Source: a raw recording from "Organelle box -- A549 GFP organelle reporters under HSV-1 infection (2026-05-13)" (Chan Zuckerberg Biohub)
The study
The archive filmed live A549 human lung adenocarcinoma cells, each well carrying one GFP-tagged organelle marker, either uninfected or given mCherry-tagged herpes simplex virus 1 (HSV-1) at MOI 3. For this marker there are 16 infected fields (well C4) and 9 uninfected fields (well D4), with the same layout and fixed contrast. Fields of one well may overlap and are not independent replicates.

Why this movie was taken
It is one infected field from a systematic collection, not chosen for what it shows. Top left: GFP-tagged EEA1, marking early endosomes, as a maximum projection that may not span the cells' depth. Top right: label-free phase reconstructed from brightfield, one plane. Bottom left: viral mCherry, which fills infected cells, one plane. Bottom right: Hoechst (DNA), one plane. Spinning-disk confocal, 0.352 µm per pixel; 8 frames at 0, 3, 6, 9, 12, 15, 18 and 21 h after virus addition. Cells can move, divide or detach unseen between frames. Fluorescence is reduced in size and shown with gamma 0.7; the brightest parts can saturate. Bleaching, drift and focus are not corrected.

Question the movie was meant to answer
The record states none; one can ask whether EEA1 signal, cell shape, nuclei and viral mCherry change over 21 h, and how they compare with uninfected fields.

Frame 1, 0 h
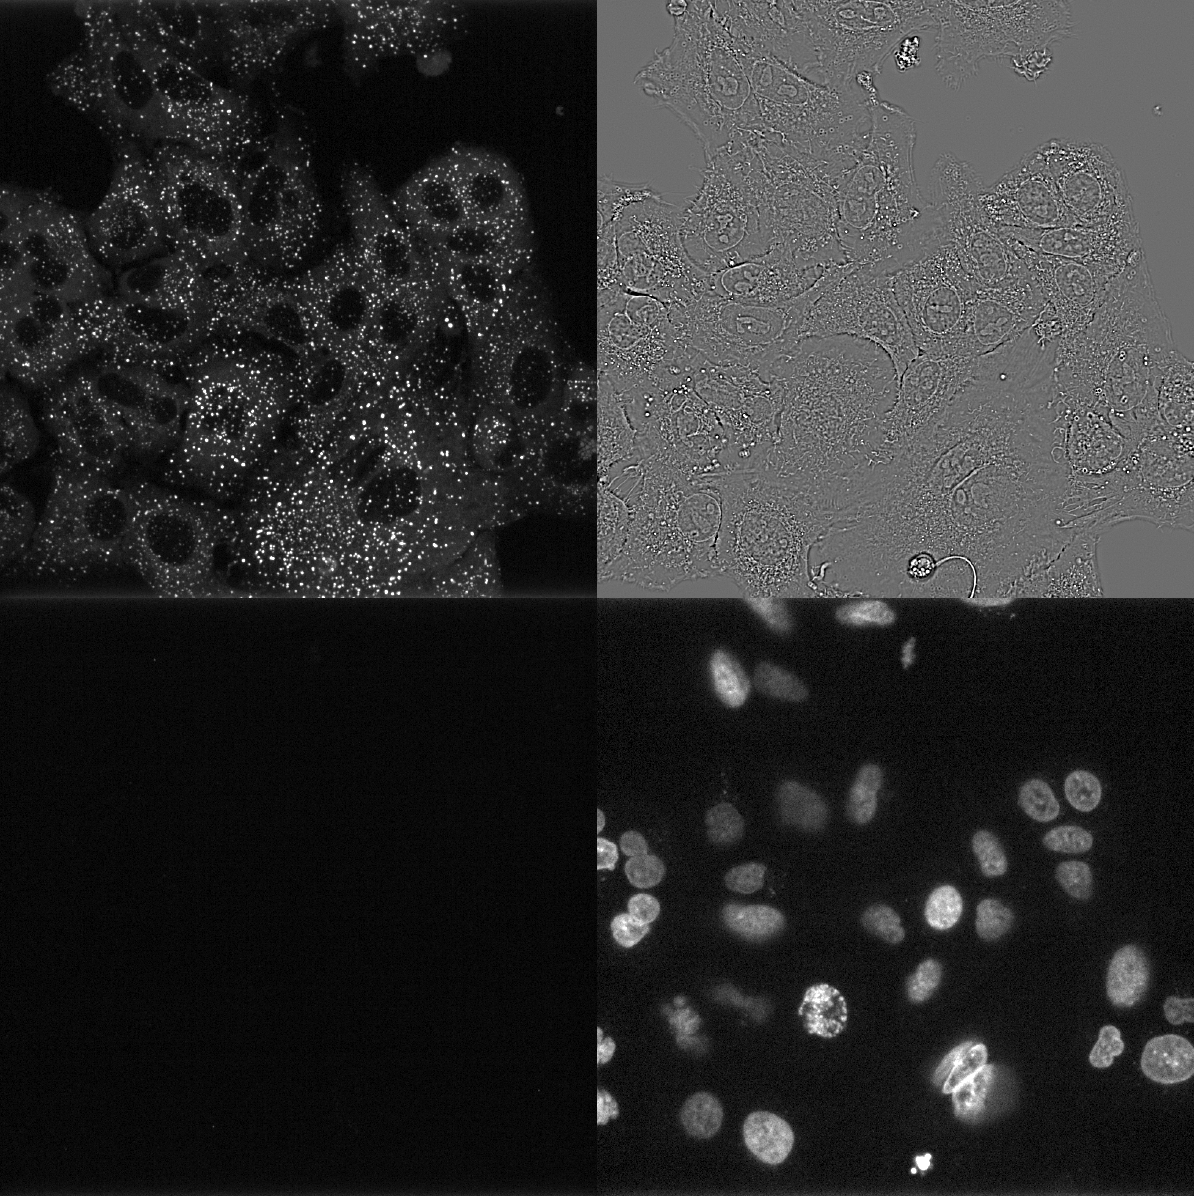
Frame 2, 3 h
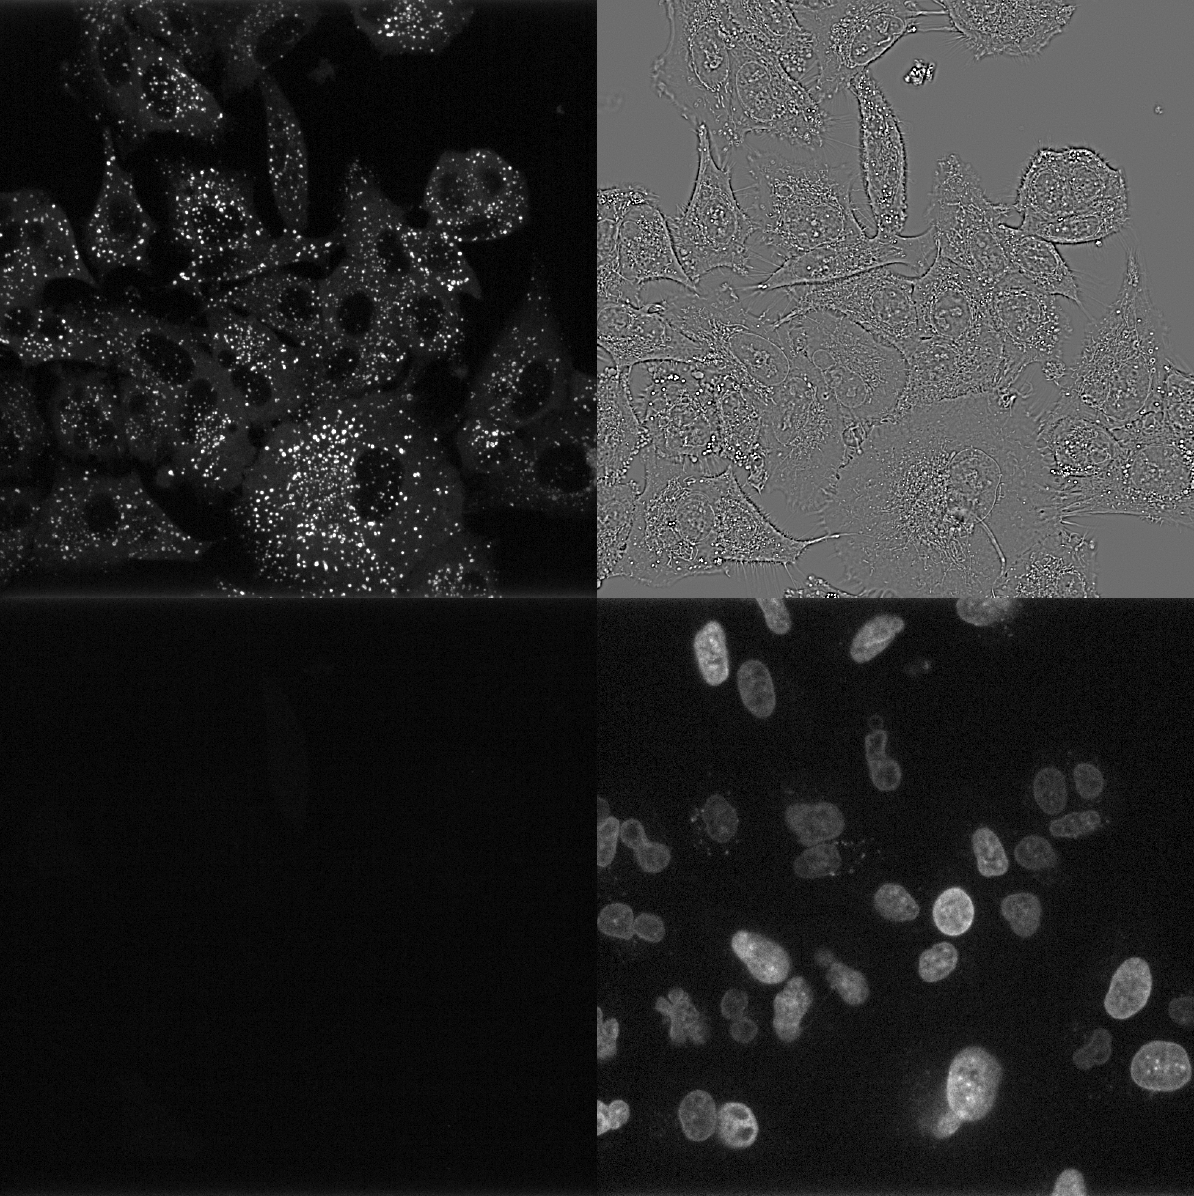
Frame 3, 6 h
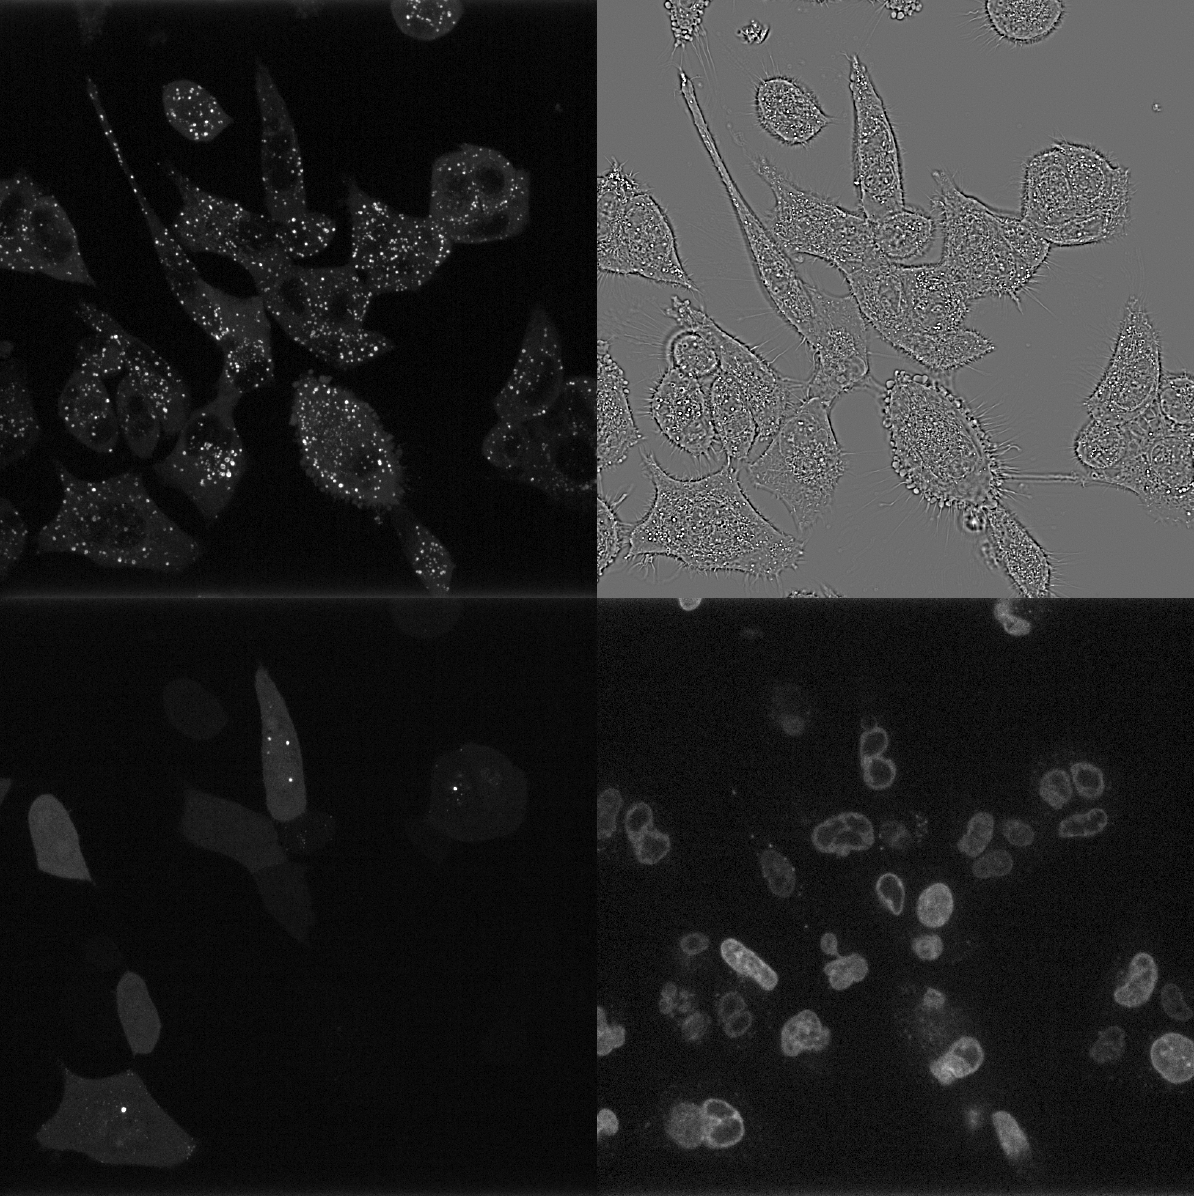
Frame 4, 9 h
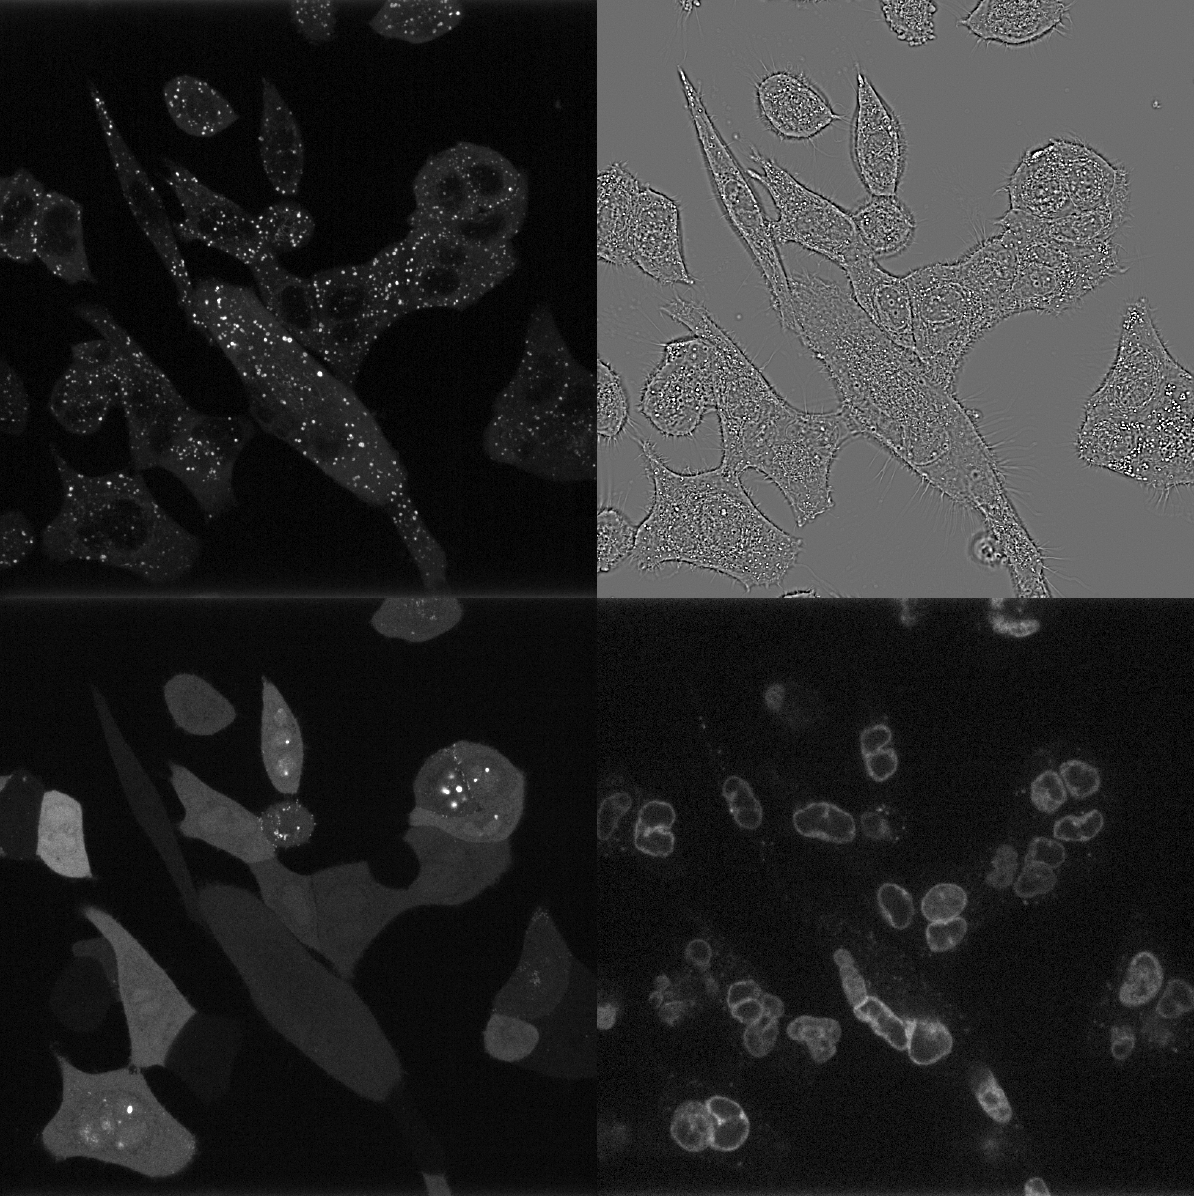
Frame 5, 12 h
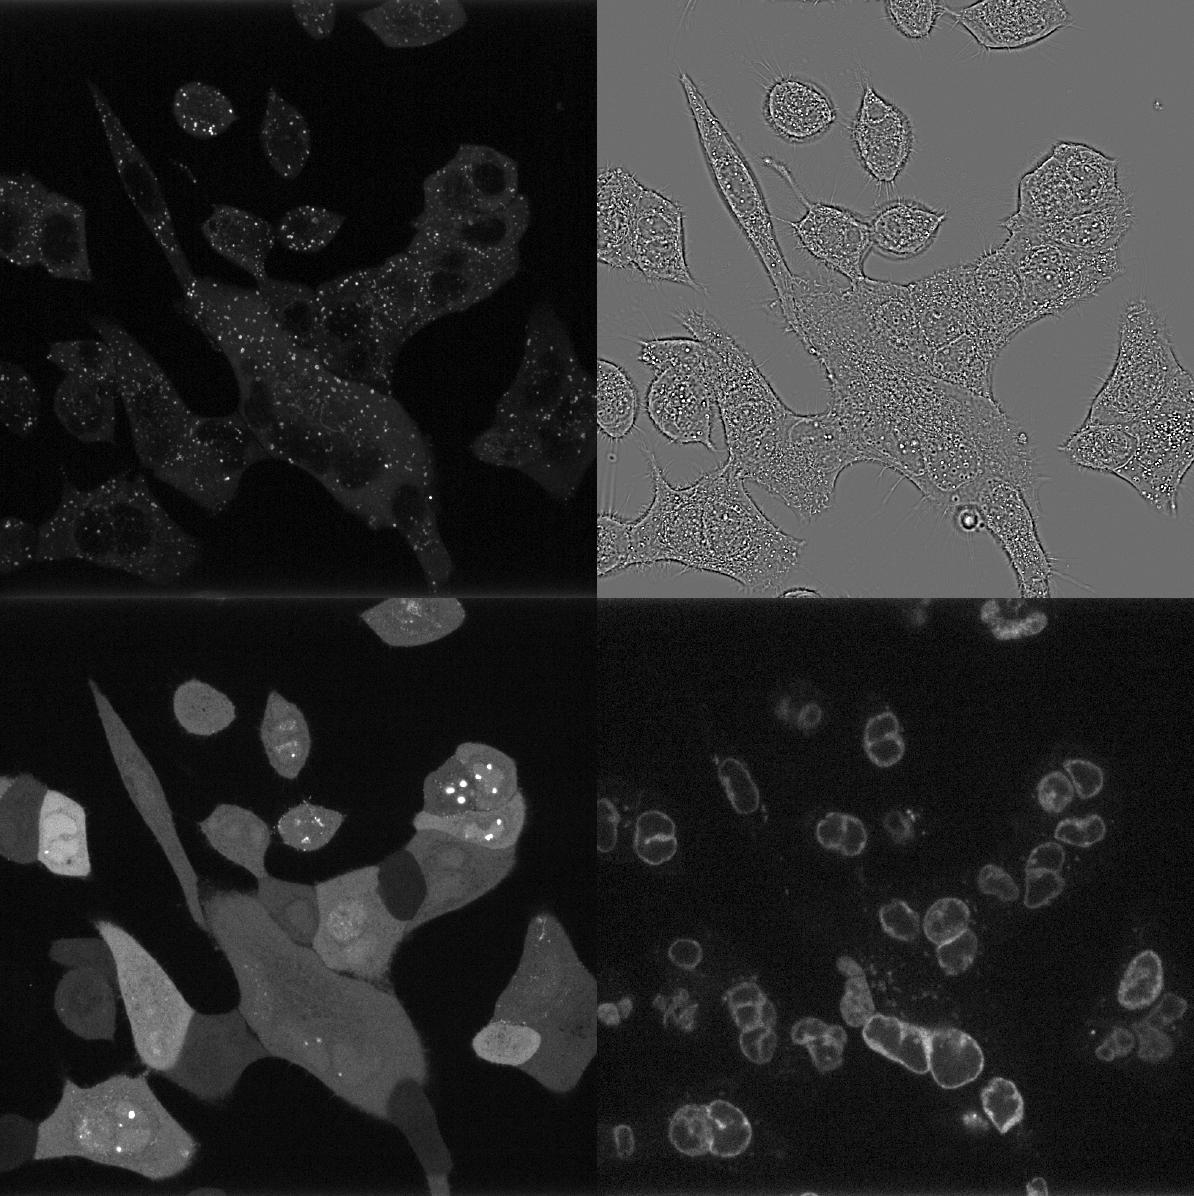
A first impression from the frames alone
Contraction precedes detectable reporter and is then reversed during productive expression. Seen: cells retract by 3 h when only two or three are faintly mCherry-positive; the giant cell is shrunken and blebbed while dark at 6 h, loses its blebs and lengthens by 9 h, and is broadly spread by 12 h as its reporter rises. Uninfected fields did not show this. Inference: entry, virion-delivered proteins or early expression may transiently raise contractility, with later adhesion recovery, rather than one-way cytopathic rounding. A reaction to the inoculum or its handling is the main rival. For the giant cell, fusion could also add area and contribute to its recovery.

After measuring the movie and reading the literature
Infected cells shrink early; few spread again
In all four infected fields examined, lung cells given herpes virus drew in by 6 hours, mostly before the virus's red marker could be seen, while two uninfected fields kept filling in; one giant cell and a few small ones spread again, but the sheet did not.

What could not be tested comes first: there is no mock or inactivated inoculum, one well per condition, and 3 h between frames, so cause and force are inferred.

A549 cells given HSV-1 draw in by 6 h in 4 of 4 infected fields. GFP coverage in the main movie falls from 0.76 to 0.62 to 0.38 at 0, 3 and 6 h, while 2 of 2 uninfected fields fill in. Phase shows the 6 h fall in 4 of 4, but only a small 3 h change, reversed in C4_5. Nuclear counts hold to 6 h, so cells shrank rather than left. At 3 h reporter-positive area is close to the uninfected level, with two or three faint cells visible with gain. Contraction before detectable reporter therefore stands. Contraction before viral gene expression does not follow: a fluorescent protein lags, and the giant cell already has a partly ring-like nucleus at 6 h while its mCherry is at or barely above background.

Reversal is true of a few cells and false of the sheet. The giant cell goes from about 4,840 µm² to 1,374 with blebs, then 2,304 and 3,095 µm² at 3, 6, 9 and 12 h. It probably fuses with a neighbour by 9 h, which could supply up to about 60% of the 6-9 h gain; from 9 to 12 h it grows with no added nucleus. Of 9 isolated components, 2 grew by over 20%, 4 held and 3 shrank. A C4_8 ball re-spread from 136 to 353 µm² with one nucleus as its reporter rose. A C4_5 cell shrank further and stayed dark. Coverage regained at most about 18% of lost area, and none in C4_5.

Could processing produce this? GFP is a maximum projection, so thin margins can drop below threshold, and fading hides late recovery; phase is one plane, but agrees on both the 6 h fall and the lack of sheet-wide recovery. Rising mCherry inflates late union coverage, so 18% is an upper bound. A projection could show overlap as fusion; a defocused ball could look smaller than it is. Neither produces the field-wide contraction seen by eye.

Vaccinia causes contraction, blebbing and re-spreading through F11 and RhoC-ROCK (PMC5425256). HSV-1 rounding is known, usually placed later. What is left as new is small: a minority of HSV-1-exposed cells reversing an early contraction. Matched mock and UV-inactivated inoculum with 10 min imaging would decide it.

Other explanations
1. Reaction to inoculum, medium or handling rather than infection (about 25%). For: one infected well against one uninfected well; no mock is recorded; retraction starts in dark cells; a C4_5 cell contracts and never turns mCherry-positive. Against: it deepens from 3 to 6 h, lasts to 21 h, and accompanies ring-like chromatin and mCherry in over 90% of cell area. Not excluded.
2. Fusion alone explains the giant cell's recovery (about 15%). For: likely merger by 9 h. Against: area exceeds the partners' sum and grows from 9 to 12 h with no added nucleus; one C4_8 cell re-spreads with one visible nucleus.
3. Mitotic rounding or loose cells resettling explains the small re-spreading cells (about 30% for those). For: the C4_8 cell is a raised, defocused ball at 6 h. Against: one nucleus throughout and no daughters seen; 3 h gaps prevent exclusion.
4. Late cell loss or exit hides a sheet-wide recovery (about 15%). For: nuclear objects fall after 6 h in C4_12. Against: other fields keep roughly stable counts and still do not recover.
5. Display, projection or threshold artefact for the contraction (below 5%). See the full report.
6. Giant cell misidentified between 3 and 6 h (about 10%). Position, bright nucleus and floating debris match, with no frame between.

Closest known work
NEAREST: PMC5425256 (opened, passages read): vaccinia makes HeLa and U-2 OS cells contract and bleb, maximal about 3 h 40 min after infection, then re-spread; F11-dependent, via RhoC-ROCK. Same sequence as the giant cell; differs in virus, cell line, in re-spreading being general there and a minority here, and in having a tested mechanism. Left as new: only that a few HSV-1-exposed A549 cells do something similar before the reporter is visible.
PMC6249643 (opened, passages read): vaccinia-infected cells shrink and recover in cycles; HSV-1-GFP HeLa cells at MOI 10 show cytopathic effect from 8-10 h, sampled at 0, 8, 10 h onward, so 3-6 h would be missed.
PMC7948757 (opened, passages read): HSV-1 in HFF cells; rounding starts when gC-mCherry appears, blebs later. Here contraction comes before mCherry, whose promoter the record does not state.
PMC10317221 (opened, passages read): rounding as classical HSV-1 cytopathic effect in HFFF; no reversal in the passages read.
PMC5850386 (opened, passages read): review; HSV-1 entry linked to Cdc42/RhoA and to myosin IIA. A possible route, untested here.
PMC5676043 (opened, passages read): single-cell HSV-1 time lapse with shape features; no contraction and recovery in the passages read.

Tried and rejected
Sheet-wide reversal: not found with GFP, phase or GFP-or-mCherry masks. Cell loss to 6 h: not supported by nuclear counts. GFP fading as the cause of the 6 h fall: rejected by phase. Fusion as the whole giant-cell recovery: disfavoured on area, one cell, uncertain outlines. Strict darkness of the giant at 6 h: cannot be decided, as the excess is about the size of the background variation. Measurements against the finding: weak 3 h phase change, reversed in C4_5; 3 of 9 components shrinking further; a C4_5 cell still blebbed and dark at 18-21 h; a C4_9 cell rounding up at 15 h. Distance-watershed splitting of confluent cells was unreliable and not used. Nine literature searches found no open report of early reversible HSV-1 contraction (39 include ten searches with the last); older or closed work may exist. Not done: the other 12 infected fields, mock, inactivated virus, inhibitors.

